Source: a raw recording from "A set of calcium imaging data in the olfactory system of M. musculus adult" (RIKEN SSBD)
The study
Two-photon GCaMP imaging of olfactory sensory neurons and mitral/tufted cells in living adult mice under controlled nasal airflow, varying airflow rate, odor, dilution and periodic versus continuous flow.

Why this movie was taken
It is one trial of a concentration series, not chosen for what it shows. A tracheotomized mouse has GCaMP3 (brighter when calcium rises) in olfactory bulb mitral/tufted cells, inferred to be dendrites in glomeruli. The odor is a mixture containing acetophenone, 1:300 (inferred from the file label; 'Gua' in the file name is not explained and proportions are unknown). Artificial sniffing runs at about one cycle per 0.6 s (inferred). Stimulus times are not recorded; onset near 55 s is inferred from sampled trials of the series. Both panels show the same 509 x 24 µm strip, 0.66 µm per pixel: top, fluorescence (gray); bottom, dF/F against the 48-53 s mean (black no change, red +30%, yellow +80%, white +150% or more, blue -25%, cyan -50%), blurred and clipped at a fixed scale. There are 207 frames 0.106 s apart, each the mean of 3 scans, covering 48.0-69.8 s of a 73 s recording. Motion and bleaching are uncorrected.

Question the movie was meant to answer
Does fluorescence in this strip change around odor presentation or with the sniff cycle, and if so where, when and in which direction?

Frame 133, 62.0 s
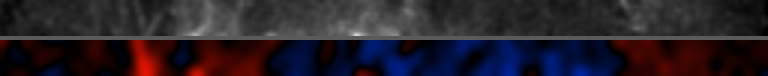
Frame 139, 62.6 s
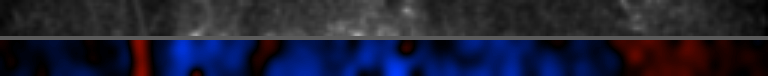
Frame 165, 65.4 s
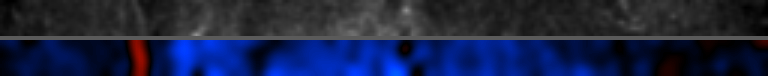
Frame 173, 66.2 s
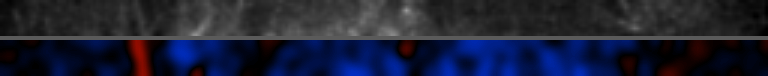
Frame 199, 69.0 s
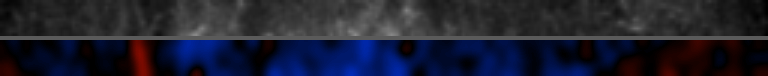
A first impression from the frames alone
The depth of the post-odor low seems to scale with each territory's earlier airflow modulation. Seen, from the noted values: the patch and its neighbor swung about 7-8% each way before odor and sink about 13-17%. The large territory swung about 5% and sinks about 10%. The end group swung only 1-2% and sinks about 5%. In the patch and neighbor, level and rhythm recover together. Inference: resting fluorescence may include calcium driven by airflow, so the low could be loss of that drive rather than active inhibition. The lows fall below the pre-odor sniff troughs, which could mean extra suppression or an indicator too slow to reach the true trough. Four territories are too few to establish a relation.

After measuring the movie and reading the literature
After odor, bulb patches dim and lose rhythm
After a strong smell ends, four patches of the mouse olfactory bulb dim and nearly lose their sniff-by-sniff flicker for several seconds; the claim that patches with bigger flicker dim more depends on how brightness is scaled, while within a patch the two recovered together in five of eight recordings, clearly patch by patch in only one.

Before odor, the glomerular territories in this strip flicker once per artificial sniff. After the odor response, four sink below their pre-odor level and almost stop flickering. The first reader proposed that the sink scales with the earlier flicker because resting calcium includes airflow-driven calcium that is then lost.

The test that would decide this, stopping airflow without odor, is not in the data, and the test of scaling came out against the finding. The numbers themselves are right: amplitudes of 6.4, 7.6, 4.8 and 1.3 % in patch, neighbor, large territory and end group, and lows of -16.0, -11.7, -8.8 and -4.0 %. But the neighbor breaks the order, and dF/F divides by fluorescence plus detector offset, which compresses dim territories. On the linearised gray panel three of four territories have similar rhythms and rho falls from 0.8 to 0.2 in both movies. Because that panel's black level is uncertain, this shows dependence on scaling rather than no relation. Smaller bins are confounded by brightness.

A narrower statement survives. Level and own rhythm recover together, beyond a no-coupling simulation, in 5 of 8 odor-driven territory-recordings; the end group (both movies) and the large territory (main movie) fail. Only 3 of 8 fit their own rhythm better than every rhythm borrowed from other territories, two by small margins, so a shared recovery time course explains part of this. The clear case is one event: in the 1:2700 movie the large territory partly recovers, then loses both rhythm and level by 69 s while its neighbor recovers fully. Its own rhythm gives rho 0.90 and the best borrowed one 0.27.

What is seen is this joint fall. Why it happens is untested. Loss of sniff-locked excitation is the best explanation at about 55 %. With a decay near 0.5 s, a slow indicator hides a mean two to three times the visible rhythm, so lows under the troughs need no extra inhibition; at 0.2 s, which one territory's fit allows, they might. Inhibition that silences the cells would produce the same pairing, and in the main movie the low follows odor response at least as well as rhythm. The neighbor's unchanged low despite a much smaller response argues the other way. The comparison territory keeps its rhythm, so airflow continued, but it also dips somewhat. Patch texture changes during the low leave some focus contribution possible.

The nearest opened paper ties M/T suppression to reduced glutamate input; a nerve-block study argues that resting firing is not mainly sensory-driven. The probable source paper could not be read. This is one mouse, two trials and four territories.

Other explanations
Active or intrinsic inhibition of M/T cells as main cause, about 30 %. For: silencing also removes rhythm and level together; lows lie below troughs; with the shorter decay constants lost drive alone may not reach the low; in main-movie bins the low follows odor response (rho -0.87; partial -0.61), more strongly than amplitude (partial -0.40). Against: that response relation is absent in the other movie (0.09, partial -0.09); C's low did not shrink with its response.
Shared brightness, offset and expression as the source of the cross-territory ordering, about 75 % for that relation. For: rho 0.8 to 0.2 on the gray scale; amplitude-brightness rho 0.86-0.90. Against: gray black level is not known to equal detector offset; n=4.
Focus or tissue shift as main cause, about 10 %. For: B's fine texture correlates only 0.62-0.63 with its pre-odor pattern during the low, C main 0.73; D's texture correlation falls to 0.87 during its second collapse; a thin process stays +12 % in main. Against: shifts at most 2 px; C in the other movie keeps texture at 0.95 while low; borders hold during D's collapse. Activity changes which processes are bright, so texture change alone is ambiguous.
Bleaching or global drift: under 5 % for B-D; contributes to A.
Airflow stopping: rejected, E keeps its sniff rhythm (4.9 and 5.3 % in 63-65.2 s).

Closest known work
Nearest opened: PMC8059884 (passages). Suppressive M/T calcium responses nearly always came with suppressed glutamate input, read as reduced excitatory drive. Left as new here: after odor, the fall in resting level accompanies loss of the sniff rhythm, including one private second collapse. The passages seen do not relate these.
PMC4585128 (passages): prolonged odor reduces later glomerular responses, attributed to peripheral adaptation; measures odor responses, not resting rhythm.
PMC7378796 (passages): baseline sniff-locking in sensory axons and M/T cells; no post-odor low in passages seen.
PMC6597857 (passages): detecting suppression depends on ongoing baseline activity.
PMC3166066 (passages): against; olfactory-nerve lidocaine did not significantly change spontaneous bulb firing or its respiratory synchrony, though block was probably incomplete.
PMC4672005 (passages): M/T adaptation; no matching result seen.
Absence of a match is limited to the open collection and passages read.

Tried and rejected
Tests needed: airflow arrest, sensory-axon imaging and inhibition block could not be run. Run: scale dependence (came out against the finding), bin-level control (against), replicate movie, no-coupling simulation and borrowed-rhythm comparison (5 of 8 and 3 of 8), registration and texture.
Processing: dF/F division by fluorescence plus offset probably produces much of the cross-territory ordering. Averaging three scans lowers a 1.67 Hz sinusoid by about 5 % equally everywhere, so it cannot create the relation. The blur mixes adjacent territories at edges. The fixed display scale does not clip the lows; the excerpt ends at 69.8 s, so full recovery of B and of D is unseen. Window fitting alone gave rho up to about 0.78 by chance in the simulation, so modest values are uninformative.
Other adverse results: D main rho ranged 0.14-0.83 with window choice; E also coupled in the main movie (0.64, p 0.048) but not clearly in the other (0.53, p 0.10); correlating window-to-window changes was too sparse to use. Independent windows were only 5 per territory and failed for A and main D. First registration script failed. Duplicated frames and saturation rejected. Literature searches 4, 11, 12, 16, 17, 22-25, 29 found no direct match; PMC6666444 unavailable.

